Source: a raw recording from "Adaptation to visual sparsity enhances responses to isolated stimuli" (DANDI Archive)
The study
The authors use two-photon calcium imaging of genetically targeted motion-vision neurons in living, head-fixed Drosophila to ask how their responses depend on stimulus sparsity, that is, whether light and dark contrast changes are rare and isolated or dense.

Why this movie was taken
It is one of many recordings covering several cell types of the ON (brightening) and OFF (darkening) pathways; it was not chosen for what it shows and may be uneventful. A subset of direction-selective T4/T5 neurons expresses GCaMP6f through SPARC labelling (R59E08 SPARC-I-GC6f, R42F06, nSyb-PhiC31), brighter when calcium rises. Female, 2-7 days old; one optic-lobe plane. Top: background-subtracted fluorescence, fixed contrast. Bottom: difference from each pixel's clip median (grey none, white brighter, black dimmer). First minute of 17 min; 195 frames, each averaging 4 raw frames at a stated 13 frames/s (about 0.31 s per frame; the file also carries a conflicting rate of 3). Stimulus identity and times, and scale, are not recorded. Speckle is photon noise; paired black and white edges may be tissue motion; faint stripes may be stray stimulus light. Both panels are smoothed; motion and bleaching were not corrected for this clip. The picture may be rotated or mirrored.

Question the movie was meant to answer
Does calcium in the labelled T4/T5 neurons change during visual stimulation, and if so where and when?

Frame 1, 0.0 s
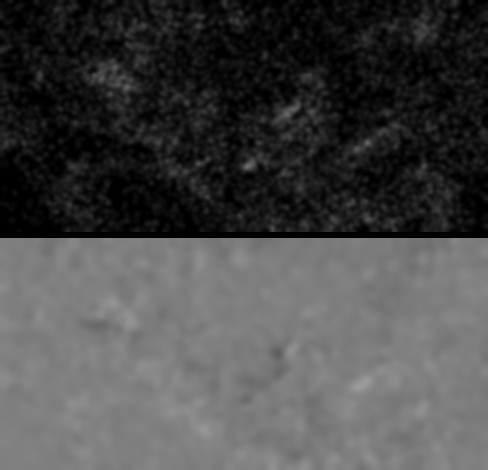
T4 and T5 neurons are the first strongly direction-selective cells in the fly's motion pathway. Other work shows that T4 dendrites in the medulla compare brightening signals from neighbouring points in visual space, while T5 dendrites in the lobula do the same for darkening. Both send axons to the lobula plate, where the four subtypes, each tuned to one cardinal direction, end in separate layers. Motion in the preferred direction depolarizes the cell and calcium enters, so GCaMP6f brightens. SPARC labels only a random subset, which helps separate the signals of individual cells or small groups. The experiment asks whether their responses depend on how isolated or crowded the contrast changes are.

At the start, the labelled neurites look mostly quiet: GCaMP6f is dim, in a few diffuse patches, two slender oblique streaks and a compact spot. The streaks are probably stretches of neurite and the spot a terminal or varicosity, but this plane does not identify the neuropil or separate T4 from T5. Most tissue sits near its median. The right-hand streak is slightly above it, perhaps from modestly raised calcium, though tissue displacement could also explain this; the paired light and dark edges at the central streak and the left patch fit a small shift better than activity.

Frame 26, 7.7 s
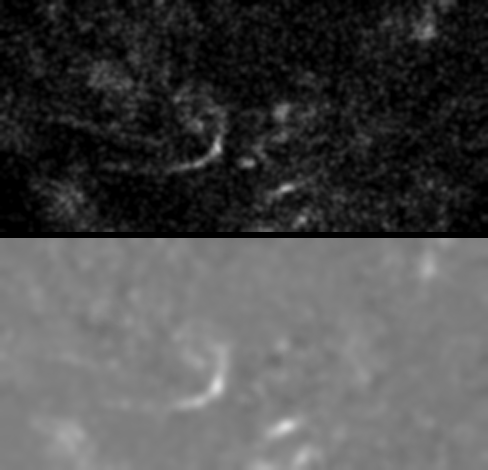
The labelled neurons are mostly quiet at first, then several thin processes brighten almost together at 7.7 s, most likely because calcium rises in them. One weaker response comes earlier: at 3.4 s the outlying patch on the far side of the arc's position roughly doubles its signal within a frame, then fades in place over the next second, as GCaMP6f would after a brief input.

For about the first 3 s the brain sits slightly displaced sideways, which explains why the compact spot dims and returns by 3.7 s and why an oblique band shows from 0.6 to 1.2 s. By 7.7 s the tissue is back in place. A faint curved trace seen at 6.5 s is now a sharp arc with a fine tail, joined by two short oblique processes and diffuse patches at opposite sides of the field. The compact spot and the rest of the labelled tissue keep their usual position and pattern, so a change in depth explains this poorly, although it could help to sharpen thin parts. Photon noise in signal-free tissue starts to rise at about this time, as it would if the screen brightened and more stray light reached the detector. A moving bright edge would drive T4 cells along its path.

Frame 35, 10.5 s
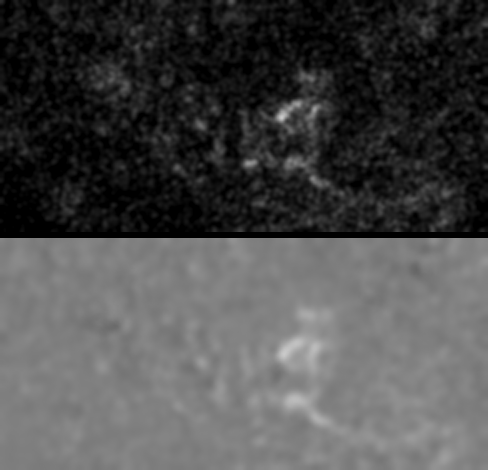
Different labelled neurites now light up in turn, most likely as calcium rises and falls in successive T4 or T5 cells. The arc and the two oblique processes dim in place, losing most of their added signal within about a second, as GCaMP6f does when calcium is cleared. As they go, a new process with a trailing neurite emerges between the compact spot and the lost oblique processes, and the arc faintly returns at 9.2 s.

The new process concentrates into a bright node from 9.5 to 10.2 s. By 10.5 s the node has dimmed while the diffuse patch above it has brightened into a hooked loop, probably part of a branched arbor. The rest of the labelled tissue keeps its usual pattern through these exchanges, with only brief sideways jitter at 9.5 to 10.5 s, which could sharpen fine outlines but does not require a move to another depth. Photon noise in signal-free tissue keeps climbing, so the screen is probably still brightening. In the retinotopic optic lobe, a bright edge travelling across the eye would excite cells with neighbouring receptive fields one after another, which could produce this order.

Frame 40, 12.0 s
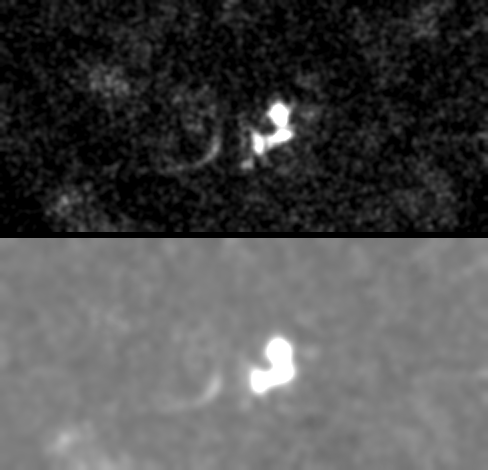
A strong, local calcium rise is the best explanation for the abrupt brightening of one labelled arbor, probably a T4 or T5 cell driven by its preferred stimulus. At 11.7 s only the dim hooked loop lay there; by 12.0 s three joined swellings, perhaps varicosities of a terminal, exceed the display range beside the compact spot. GCaMP6f can rise that fast. The compact spot and the rest of the labelled tissue hold their place and pattern in this frame, which argues against a shift in depth. The swellings do not match the loop in outline, so they probably belong to a different neurite that overlaps it.

Other cells respond just before. The outlying patch nearly triples its signal by 11.1 s, as a ring with a fine tail, and declines in place to near its earlier level by 12.0 s; a lobed cluster peaks at 11.4 s, and the arc returns at 11.7 s. With the tissue steady, this staggered order most likely reflects cells with neighbouring receptive fields responding in turn, as a moving bright edge would cause while the screen appears to be brightening. A smooth decay in place would support calcium in the arbor.

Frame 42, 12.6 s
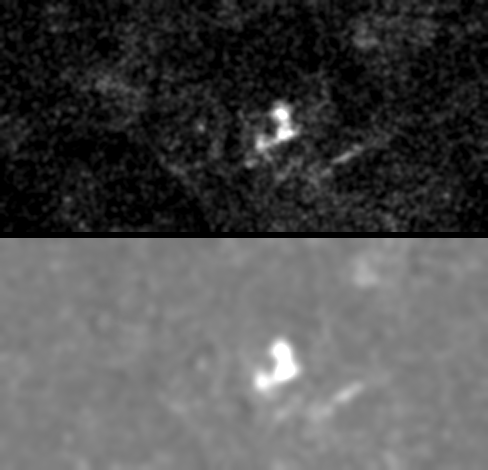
The labelled arbor is probably clearing the calcium that entered around 12.0 s, as its drive weakens and pumps and exchangers remove the ion. Its three joined swellings keep their positions while their signal falls, modestly by 12.3 s and to about half by 12.6 s, when the lower swelling is the dimmest. A fast rise followed by a decline over several hundred milliseconds suits GCaMP6f, although display saturation hides the true peak and early decay.

The surrounding neurites behave differently: the arc is almost lost by 12.3 s, and an oblique streak appears at 12.6 s, close to where one lay at the start, with a faint patch beyond it. The brain shifts only slightly sideways and the rest of the tissue keeps its usual pattern, so this exchange probably reflects other cells entering and leaving their own responses more than a change in depth. Because the arbor keeps its shape and the compact spot persists, a brighter neurite merely shifting into the plane is unlikely. Whether a visual stimulus drove the response remains unknown, though photon noise in signal-free tissue is still rising, as if the screen were brightening.

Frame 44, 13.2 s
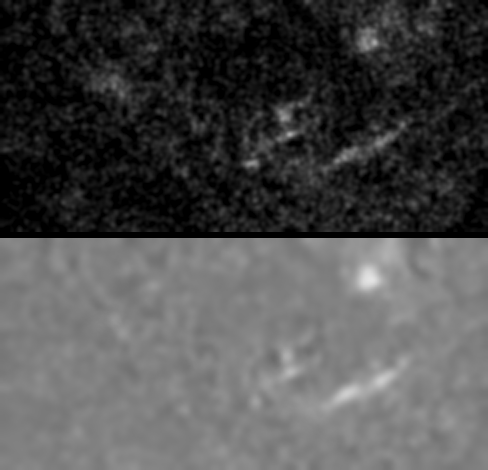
The labelled arbor has cleared most of its calcium, probably because its excitatory drive has ended and pumps and exchangers are restoring the resting level. Its three swellings fade in place: at 12.9 s the upper one is still bright and the lower one faint, and by 13.2 s only weak remnants sit slightly above the median. The compact spot persists, so loss of the whole plane is unlikely. A transient of just over a second fits GCaMP6f after brief input, although a slight sideways shift of the brain at 12.9 to 13.2 s may have altered the arbor's outline.

Other neurites respond as this one recovers. On the far side of the oblique streak, a compact focus more than doubles its signal at 12.9 s, beyond the range of the difference view, and is dimmer by 13.2 s. The streak extends away from the arbor at 12.9 s, while the stretch nearest the arbor stays about as bright and then dips a little. Calcium rising along more of one neurite could do this, or a slight shift could bring more of a slanting neurite into the plane; the movie does not separate them. The staggered timing suits neighbouring receptive fields being crossed in turn.

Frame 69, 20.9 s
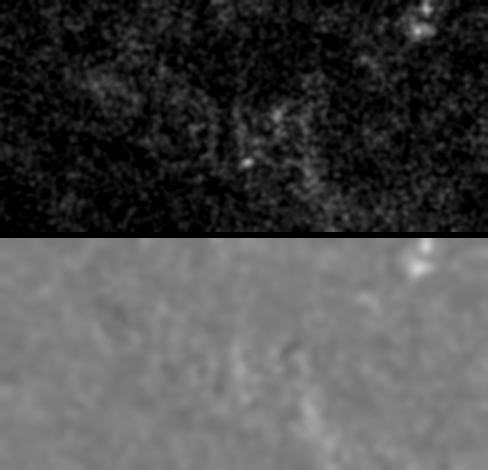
As the labelled arbor that surged at 12.0 s stays near rest, a group of varicosities beyond the oblique streak probably takes in calcium strongly. A compact focus at the field's edge, separate from the one seen at 13.2 s, rises about fourfold by 13.5 s, peaks beyond the display range at 13.8 s and falls to under half by 14.5 s. That rise and fall in place, with the compact spot still visible, suits GCaMP6f after a brief input. It is the last in a series of responses that began around 7.7 s, as a moving edge would leave behind it.

The oblique streak fades over about 2.5 s, its stretch nearest the arbor first. The bright focus and a close neighbour do not return fully to rest: both stay modestly raised to 20.9 s. Weak sustained drive could hold them up, but a small sideways offset of the brain, present for much of this time, may also keep these varicosities in view.

Elsewhere the neurons are quiet. Photon noise in signal-free tissue levels off at its highest value, so the screen is probably bright and steady, a condition that should drive motion-sensitive cells little. A faint band below the arbor at 20.9 s is too weak to call a response.

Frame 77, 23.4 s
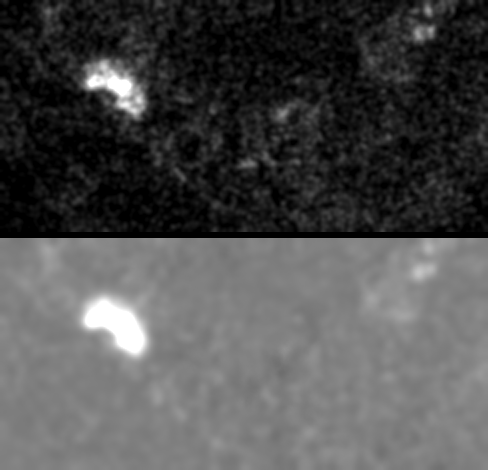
The labelled arbor at the outlying patch probably now takes in calcium strongly, as expected if its T4 or T5 cell has just met its preferred motion. The patch was dim and diffuse through 22.5 s; by 23.1 s it is a mottled oval at about twice its resting signal, and by 23.4 s a crescent of swellings, probably varicosities, exceeds the display range at about five times rest. Fluorescence rising where labelled tissue already lay, within a second and with the rest of the plane steady, suits GCaMP6f after strong drive. The crescent resembles the patch's outline at 3.4 s more than the ring of 11.1 s, so two overlapping neurons may share this place. The crescent arbor is called the second arbor from here on.

Other neurites respond first. The two distant foci rise briefly at 21.5 s, when a sideways shift of the brain may contribute, then weaken. Beyond the patch, a thin process with a bright bead appears at 22.8 s and has largely faded by 23.4 s, as a separate brief transient would. The first arbor stays quiet, so the strong rise is local. Photon noise in signal-free tissue is now falling, so the screen is probably darkening; a moving dark edge would drive T5 cells.

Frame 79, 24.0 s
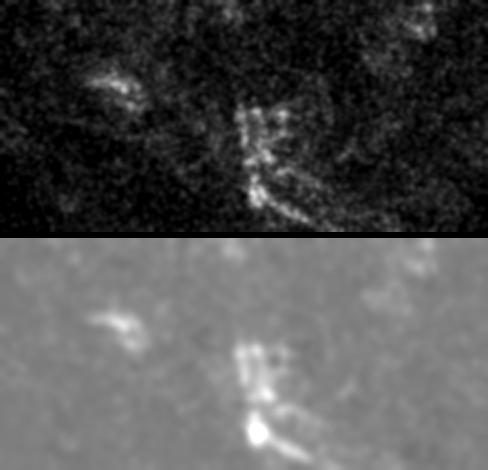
The second labelled arbor is probably already clearing its calcium, while another branched neuron, or a few overlapping ones, begins to respond beside the compact spot. The crescent of swellings loses about half its added signal by 23.7 s, then dims further by 24.0 s, keeping its place and general curve. With the rest of the labelled tissue steady, that decay in place supports a brief calcium transient.

At 23.7 s only faint specks lay around the compact spot. By 24.0 s beaded, roughly parallel branches converge toward a bright node, from which a neurite runs away with a fainter process alongside. Calcium rising in one connected cell, or in a few overlapping ones, could reveal all these parts within one frame, as might happen when a T4 or T5 cell meets its preferred motion. The compact spot and distant foci hold position and the rest of the plane keeps its usual pattern, which favours calcium over an arbor moving into focus. Photon noise in signal-free tissue continues to fall, so a dark edge crossing the eye is a likely drive, and T5 the likelier cell type. Further brightening in place would strengthen this.

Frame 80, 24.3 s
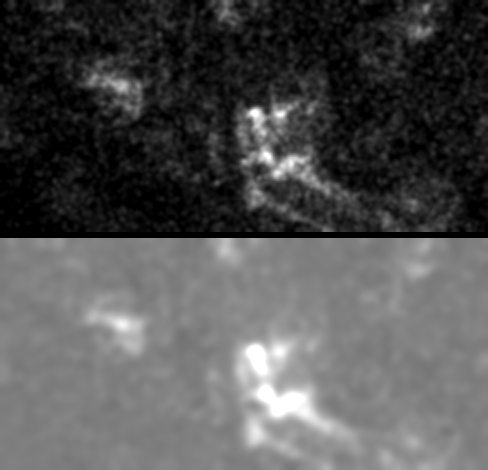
The branched structure beside the compact spot now looks more like two or more overlapping neurites responding in quick succession than one cell filling evenly with calcium. The bright node and the neurite leaving it lose about a third of their signal within one frame, while the fainter process alongside more than doubles and joins the lower swellings of the arbor. Among the upper branches, an inner one gains a bright swelling while the outermost holds steady. These parts lie close together, so a dark edge reaching neighbouring receptive fields in turn could light one as the next declines, and one cell could be recovering as its neighbour responds.

A small sideways shift of the brain, no more than the width of a neurite, accompanies the change and may alter which fine branches lie in the plane, but the rest of the labelled tissue keeps its usual pattern. Calcium is therefore the likelier main cause: the swellings that brighten already lay there at 24.0 s and now exceed the earlier node, as a T4 or T5 terminal might under preferred motion. The second arbor pauses in its decline, staying moderately bright in place with a softer outline.

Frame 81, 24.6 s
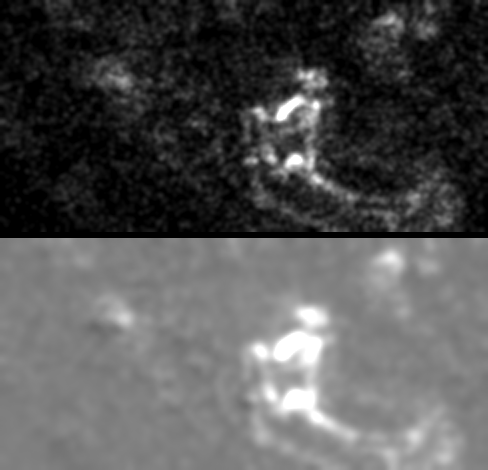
A branched neuron probably holds high calcium now, most strongly in two parts of its arbor. The inner upper branch, which at 24.3 s carried only one bright swelling, becomes a rod beyond the display range, with more than twice its signal one frame earlier. The larger lower swelling also brightens close to where it lay. Strong drive onto a T4 or T5 cell could produce such a rise.

The outer upper branch and the lower parallel process lose about half their signal, while a side branch and a separate cluster beyond the rod appear within the same frame. The brain shifts a few pixels sideways, about a neurite's width, which may contribute, but the rest of the tissue still matches its usual pattern once that shift is allowed for. Overlapping neurites responding in turn is therefore at least as likely as a change in depth. The rod, cluster, lower swelling and departing neurite together repeat the hooked loop, node and trailing neurite of 10.5 s. Structures that brighten together on two occasions probably belong to one cell, or to cells with shared drive.

The second arbor fades further, consistent with continued clearance, while a patch brightens beside the distant foci.

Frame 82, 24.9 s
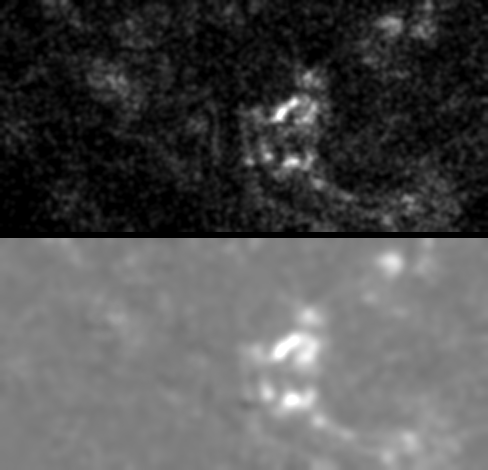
The branched neuron is probably starting to clear its calcium, since its parts now dim together and in place instead of trading brightness as they did over the previous two intervals. The rod narrows but remains the brightest part, the larger lower swelling drops from beyond the display range, and the outer upper branch, the cluster beyond the rod and the departing neurite all weaken. A shared fall is what one connected cell would show as its drive ends and pumps and exchangers remove the ion, though overlapping cells recovering together would look similar.

The rod and lower swelling lose roughly a third to two-fifths of their added signal in this frame, and the thin side branch about half. Thin branches clear calcium faster because they have more membrane for their volume, and a slight sideways shift may also have moved them partly out of the plane. A modest difference like this needs no change in depth. The side branch is faint but still visible, so its link between the upper and lower parts is plausible and not proven.

The second arbor fades a little further toward rest, while the distant foci persist, so the dimming is not uniform across the plane.

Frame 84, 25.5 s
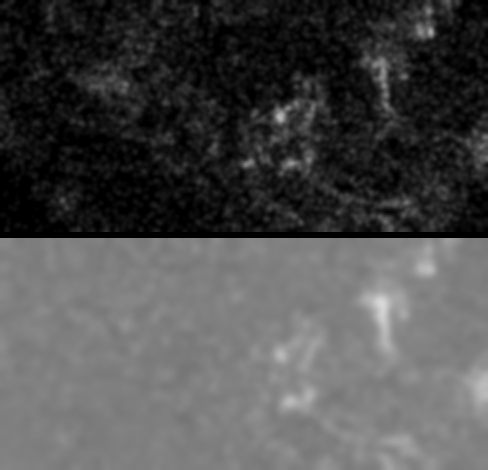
The branched neuron is probably clearing most of its remaining calcium, while a different neurite begins its own brief response. The rod drops steeply by 25.2 s and by 25.5 s leaves little more than a bright bead at one end. The lower swelling falls slightly later. Decay in place, with the compact spot still present, suits a transient ending after drive stops. The uneven timing could come from local differences in clearance or from overlapping cells.

Between this neuron and the distant foci, a faint forked trace at 25.2 s becomes a T-shaped process with a long stalk by 25.5 s, its signal about tripling in one frame. The tissue lies at its usual position and matches its usual pattern as well as at any time so far, so a calcium rise explains this better than refocusing. It could be a further T5 cell reached by the same dark edge, as photon noise in signal-free tissue is still falling. One distant focus disappears meanwhile as its neighbour first brightens and then persists, a diffuse patch appears at the far edge, and the departing neurite fades near the arbor. The second arbor remains near rest.

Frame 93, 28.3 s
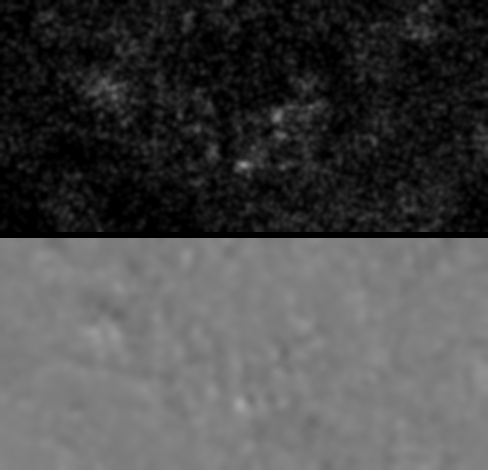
The labelled neurons settle back to rest, probably because drive has ended and calcium has been cleared. The branched neuron loses its remaining excess signal between 25.8 and 27.1 s. Its bead and nearby branches stay visible in place, close to their median brightness by 27.4 s. Since this part of the arbor has not left the plane, its late fall fits calcium clearance better than loss of focus.

The T-shaped process loses over half its added signal by 25.8 s and is almost gone by 26.5 s. As its crossbar fades, its stalk continues in a faint curve toward the patch at the far edge, so the two may belong to one neurite. With the tissue close to its usual place, this rapid rise and fall is most simply a brief calcium transient along that neurite.

From 27.1 s no strong new response appears. Photon noise in signal-free tissue has fallen to its lowest level, so the screen is probably dark and steady, which gives motion-sensitive cells little to signal. Paired light and dark edges at the patch of the second arbor's opposite flank, with a weaker counterpart beside the compact spot, come from a small sideways displacement of the brain by 28.3 s.

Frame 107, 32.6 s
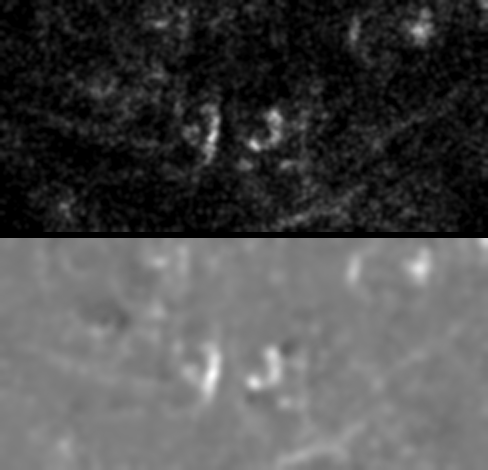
The brain shifts sharply, sideways and probably in depth, while calcium may also be rising in some labelled neurites. The neurons stay near rest until 30.5 s. At 30.8 to 31.1 s a hooked process beside the compact spot strengthens modestly while the tissue is only slightly displaced. Its curve matches the first arbor, the one that surged at 12.0 s, so that cell may be starting a second, weaker response.

At 32.0 s the displacement becomes large. The compact spot and the second arbor's patch dim, dark edges flank the hook, and the tissue no longer resembles its usual pattern well even after the sideways shift is allowed for. Oblique fibres and separate foci appear far from the hook, and by 32.6 s the hook is brighter and a curved process on the other side of the spot has sharpened abruptly. Much of this probably reflects movement. Some may not: one oblique process at 32.3 s lies close to where one of those at 7.7 s lay, and photon noise in signal-free tissue is rising again, so the screen is probably brightening as it did then. Calcium and movement cannot be separated in these frames.

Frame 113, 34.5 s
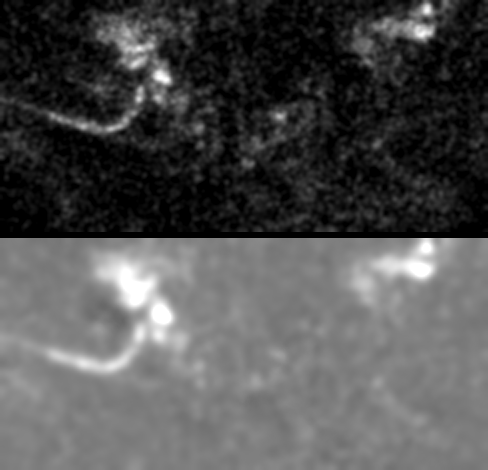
A neuron with a tufted arbor most likely takes in calcium strongly as the brain settles back toward its usual place. Its tuft, a bright bead and a long curved neurite all appear between 34.2 and 34.5 s, the tuft about sixfold brighter in one frame. GCaMP6f can rise that fast in one connected cell. By 34.5 s the rest of the labelled tissue lies within a pixel or two of its usual position and has recovered its usual pattern, so movement does not readily explain a new, very bright neuron. The distant foci brighten in the same frame and join into a branched cluster, so other cells are probably driven too. Photon noise in signal-free tissue is rising, as it would during a bright edge that excites T4 cells. Decay in place would support calcium.

Before this, the displaced brain complicates the picture. The curved process dims from 32.9 s while the swelling beside it strengthens, then both fade by 33.8 s, and the oblique fibres are mostly lost by 33.5 s. The hook, which has the first arbor's shape, stays bright to 33.8 s and fades by 34.5 s as the displacement reverses. It may combine a calcium rise with a better view of that arbor.

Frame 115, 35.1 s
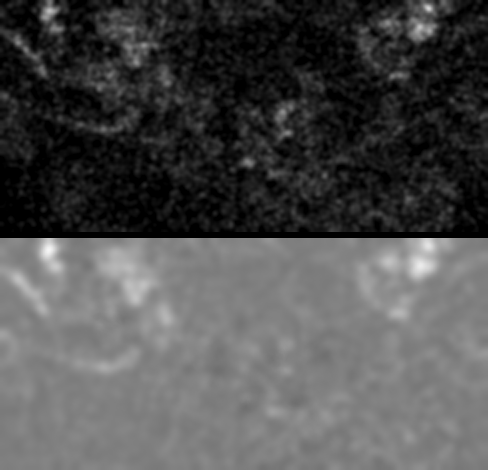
The tufted neuron probably clears calcium while other cells respond in turn. Its tuft, bead and long curved neurite all dim in place, clearly by 34.8 s and to faint remnants by 35.1 s, the tuft falling to less than half within about 0.6 s. This shared decay is what one connected T4 or T5 cell would show after a brief drive, and it strengthens the calcium reading. The bead and the neurite's end nearest the tuft fall faster than the tuft, as thinner parts may. The rest of the labelled tissue is steady and close to its usual position, so movement contributes little.

At 35.1 s an oblique process and a small bright cluster appear abruptly on the far side of the tuft, where neither was evident at 34.8 s. They have the same shape and place as the process and bead that lit briefly at 22.8 s. With the plane steady, a repeated calcium transient in that neurite explains them better than refocusing. The distant branched cluster meanwhile loses its linking branch and opens into a partial ring, as its brightest parts decline and a dimmer arbor shows beside them.

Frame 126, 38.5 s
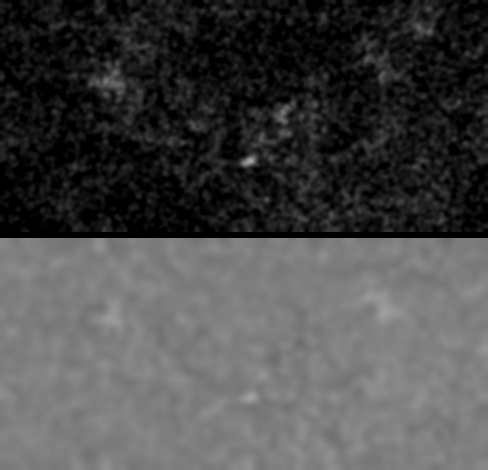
The labelled neurons return to rest, most likely because drive ends and their remaining calcium is cleared. The tufted neuron's remnants and curved neurite are nearly lost by 35.7 s. The oblique process and small cluster beyond it peak at 35.4 s, fall to about half by 35.7 s and are near rest by 36.0 s, a brief transient of their own. The second arbor's diffuse patch is visible again between them. The tissue holds its usual position and pattern throughout, so these falls fit GCaMP6f decay better than refocusing, and cells responding in turn remains the simplest account.

The distant ring-shaped arbor behaves separately. Its brightest lobes drop first, then its lower part rises again from 36.0 s to a small peak at 36.6 to 36.9 s and shrinks to a weak focus by 37.8 s. With the plane steady, this is probably a second, weaker calcium response there rather than slow recovery.

The compact spot flickers without a sustained trend, and no strong new response follows. Photon noise in signal-free tissue is levelling off near its maximum, so the screen is probably becoming bright and steady, as it was while these neurons were quiet before 21 s.

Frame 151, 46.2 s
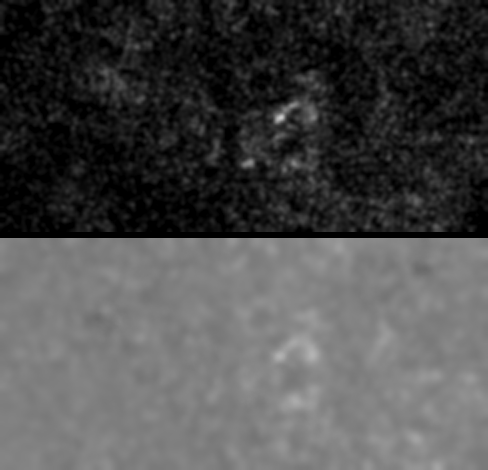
The labelled neurons stay near rest until 44.9 s, then several respond weakly, most likely through brief calcium rises. The first is a long curved neurite between the hooked arbor and the far edge: faint at 45.2 s, it about triples its 44.9 s signal by 45.5 s, together with a patch at the field's margin, and both fall to about half by 46.2 s. It follows the path of the T-shaped process and its curved stalk at 25.5 to 25.8 s. The brain is steady in its usual place, so the same cell probably responds again.

The hooked arbor beside the compact spot rises next. Its faint curve was already there at 43.7 and 44.9 s; from 45.8 to 46.2 s both limbs are brighter in the same place, and a smaller patch across a dim gap has risen too. These lie where the branched neuron's upper branches and lower swelling surged around 24.6 s, so they probably belong to that neuron or its close neighbours, under weak drive.

The second arbor's patch had been weakly raised from 39.7 to 42.5 s, too subtly to call a response. Photon noise in signal-free tissue, high through 43 s, begins to fall, so the screen is probably darkening and T5 cells are the likelier responders. Decay in place would favour calcium in the hooked arbor.

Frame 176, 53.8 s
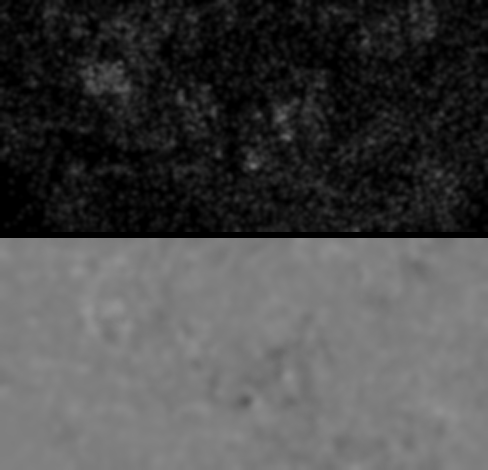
The hooked arbor beside the compact spot probably takes in a strong pulse of calcium and then clears it. After changing little to 47.7 s, its limbs and an adjoining upper swelling climb from 48.0 s and peak beyond the display range at 48.9 s, all parts already faintly visible beforehand. They fall together in place to about half by 49.8 s and near rest by 50.8 s, while the compact spot persists. That shared rise and decay suits GCaMP6f in one strongly driven T4 or T5 cell, or overlapping cells. The shape matches the rod and upper cluster of the branched neuron at 24.6 s, and not the first arbor of 12.0 s, so the branched neuron is probably responding again. Its lower swelling does not surge this time, so that part may belong to another cell or respond to a different stimulus.

A neurite at the field's edge, beyond the second arbor's patch, peaks earlier, at 47.4 s. A diffuse far patch brightens at 48.6 s, close to where the branched neuron's departing neurite ended. Photon noise in signal-free tissue falls until about 50 s, so a dark edge may be the drive, and T5 the likelier type. From 51.4 s the neurons are quiet; the hook and spot dip slightly below their medians through a small sideways displacement.

